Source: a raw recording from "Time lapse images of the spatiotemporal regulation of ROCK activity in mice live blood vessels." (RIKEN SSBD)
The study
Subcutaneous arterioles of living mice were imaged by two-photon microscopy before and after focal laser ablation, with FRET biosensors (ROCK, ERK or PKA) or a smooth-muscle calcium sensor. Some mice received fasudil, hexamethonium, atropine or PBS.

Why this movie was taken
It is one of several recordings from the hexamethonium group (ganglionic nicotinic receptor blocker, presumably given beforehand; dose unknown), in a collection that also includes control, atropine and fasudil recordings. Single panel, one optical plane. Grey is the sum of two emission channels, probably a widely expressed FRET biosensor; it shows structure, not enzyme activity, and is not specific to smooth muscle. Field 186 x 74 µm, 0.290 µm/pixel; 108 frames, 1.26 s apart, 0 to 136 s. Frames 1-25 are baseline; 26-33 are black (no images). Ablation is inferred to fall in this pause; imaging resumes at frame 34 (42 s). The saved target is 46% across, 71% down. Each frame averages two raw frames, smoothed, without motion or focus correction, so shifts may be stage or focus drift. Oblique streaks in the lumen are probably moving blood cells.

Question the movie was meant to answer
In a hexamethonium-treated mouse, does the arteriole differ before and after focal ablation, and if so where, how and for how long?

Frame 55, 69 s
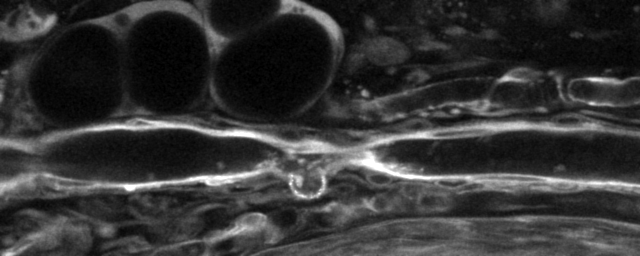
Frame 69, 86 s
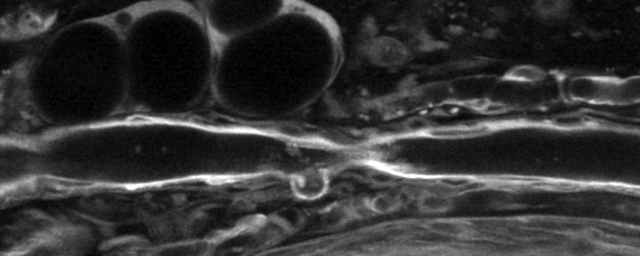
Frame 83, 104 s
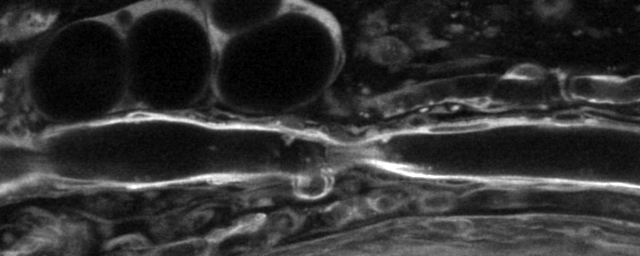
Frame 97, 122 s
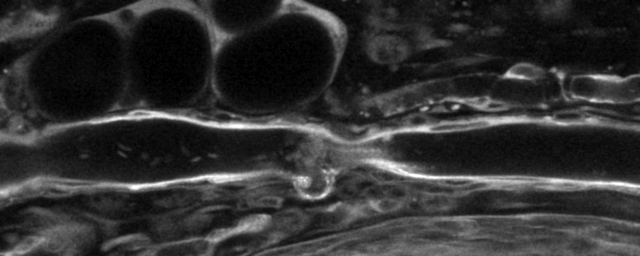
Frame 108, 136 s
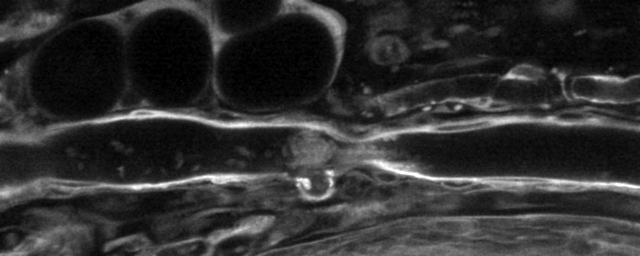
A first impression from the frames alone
The plug appears late, starting at the waist, after the wound has lain open. Seen: from about 78 to 104 s the lumen over the wound is largely dark with only sparse specks, then granular material starts against the waist at 108-111 s, spreads back toward the supply side and rounds into a smooth-edged body about 13 by 10 µm by 136 s. Established: platelets normally adhere to exposed matrix within seconds. Inference: constriction may have kept platelets away, so the plug began only when delivery returned, and the waist may act as a sieve that seeds it. The smoothing at the end resembles contraction of a platelet mass.

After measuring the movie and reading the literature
Platelet-like plug starts late at the pinch point
In one of six recordings, about a minute after imaging resumed following a laser wound, a granular and probably platelet-rich plug grew from the still-pinched part of a small artery back across the wound mouth; why it was late is untested.

No label, z-stack or flow measurement exists here, so the identity of the plug and the cause of its lateness are untested, and the available proxy for platelet delivery proved unreliable. What can be shown is the growth itself, in one movie.

After focal ablation this arteriole clamps down, then opens again on both sides, leaving a narrow waist just right of the wound crater. As the walls part, the bright edge retreats towards the waist until about 95-102 s. It then reverses and travels back about 11 um at 0.55 um/s, levelling off near 122 s. Grey over the wound falls to 43 at 102 s and more than doubles by 132 s, while adipocyte, nearby tissue and throat do not rise. The edge gains granules and later rounds off. Two-frame averaging could soften the late texture but cannot make an edge reverse; entry from another plane is unlikely, not excluded.

The wound was not bare beforehand. Its core stays grey, and specks cling to its lips from about 58 to 96 s before most vanish: debris or early unstable aggregates.

Moving particles left of the waist rise from 1-2 to 8 per frame as the front starts, and dwindle on the right. This suits a waist that holds platelets back. Yet only 1.56 per frame are detected at baseline under brisk flow, so the rise may merely show cells slowing, and lumen brightness gives no independent support.

Across movies the count is against a rule. In atropine 4c, material packs at and beyond the wound after the upstream segment reopens. Hexamethonium 3b is unclear. Hexamethonium 7c gathers material within seconds while the lumen is open; that fits delivery being limiting but is not a late plug. Hexamethonium 6b and the control reopen without a lumen plug. A late build-up is thus seen in 2 of 6 movies including this one, and a measured front from the waist in 1 of 6. Here, too, plugging lags the first parting of the walls by 30-40 s, so reopening alone is not the trigger. Drug effects cannot be judged.

My reading is a platelet-rich mass accreting from the waist (likely), with withheld delivery as one possible cause (about one in three); regrowth of an early aggregate is the main rival. Constriction-promoted aggregation is known, chiefly downstream of a narrowing, as are sensor-bearing platelet thrombi that shrink and regrow. What is left as new is the presumed upstream growth from a spastic waist over its wound. The source paper was not found.

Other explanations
(a) Second phase of an early thrombus: crater fill and mouth specks are a first aggregate, partly lost, and the late body regrows. For: grey core and a dome at the mouth at frames 80-82. Against: the front is continuous with the waist. Likelihood 0.3; it overlaps with accretion from the waist and removes the need for withheld delivery.
(b) A pre-formed mass moving into the plane. For: single plane, residual focus/tissue movement. Against: steady front, granules attaching frame by frame, adipocytes and crater stable. Likelihood 0.08.
(c) Wall re-constriction or endothelial debris. For: debris and bright wall lie at the waist. Against: the wall lines stay apart while the space between fills. Likelihood 0.07.
(d) Leukocyte or red-cell packing. No label excludes it; grains are small. Likelihood 0.05.
(e) Late smoothing as platelet contraction: internal streaks lean towards the waist, but packing under pressure or two-frame averaging would look alike. Undecided.

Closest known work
Nearest opened: PMC6763557 (passages), a review: vessel constriction creates shear gradients that promote platelet aggregation, chiefly post-stenosis (citing Nesbitt and others). Same: a narrowing promotes an aggregate. Differs: here the growth is on the presumed upstream face of a wounded, spastic waist. What remains new is that geometry and its late timing in 1 movie.
PMC6191445 (opened at passages): FRET-sensor platelets in laser- and pipette-injured cremaster arterioles with cycles of aggregation and disaggregation. Same: sensor-bearing platelet thrombi in arterioles, loss and regrowth. Differs: arterioles selected for unperturbed flow; spasm not treated in the passages read.
PMC7664321 (opened at passages): review of intravital platelet methods; returned passages describe no spasm-delayed plug.
PMC8445961 (abstract opening only): venous puncture plug structure; different vessel.
Established knowledge, not tested: textbook haemostasis places vascular spasm before the platelet plug.

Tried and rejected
Grey over the wound alone: confounded before frame 76 by reopening walls, so a front track and kymograph were used. Local registration failed before frame 45 (shifts above 100 px); those values were not used. Lumen mean grey as a measure of platelet delivery: no robust rise. Particle counts as a measure of delivery: rejected, because the detector misses fast cells at baseline. Static particle detection caught wall objects, replaced by a temporal-median method with an adipocyte control. Onset delay across movies was not tabulated: ROIs in 3b, 4c and 6b mix wall with plug, so those are visual calls.

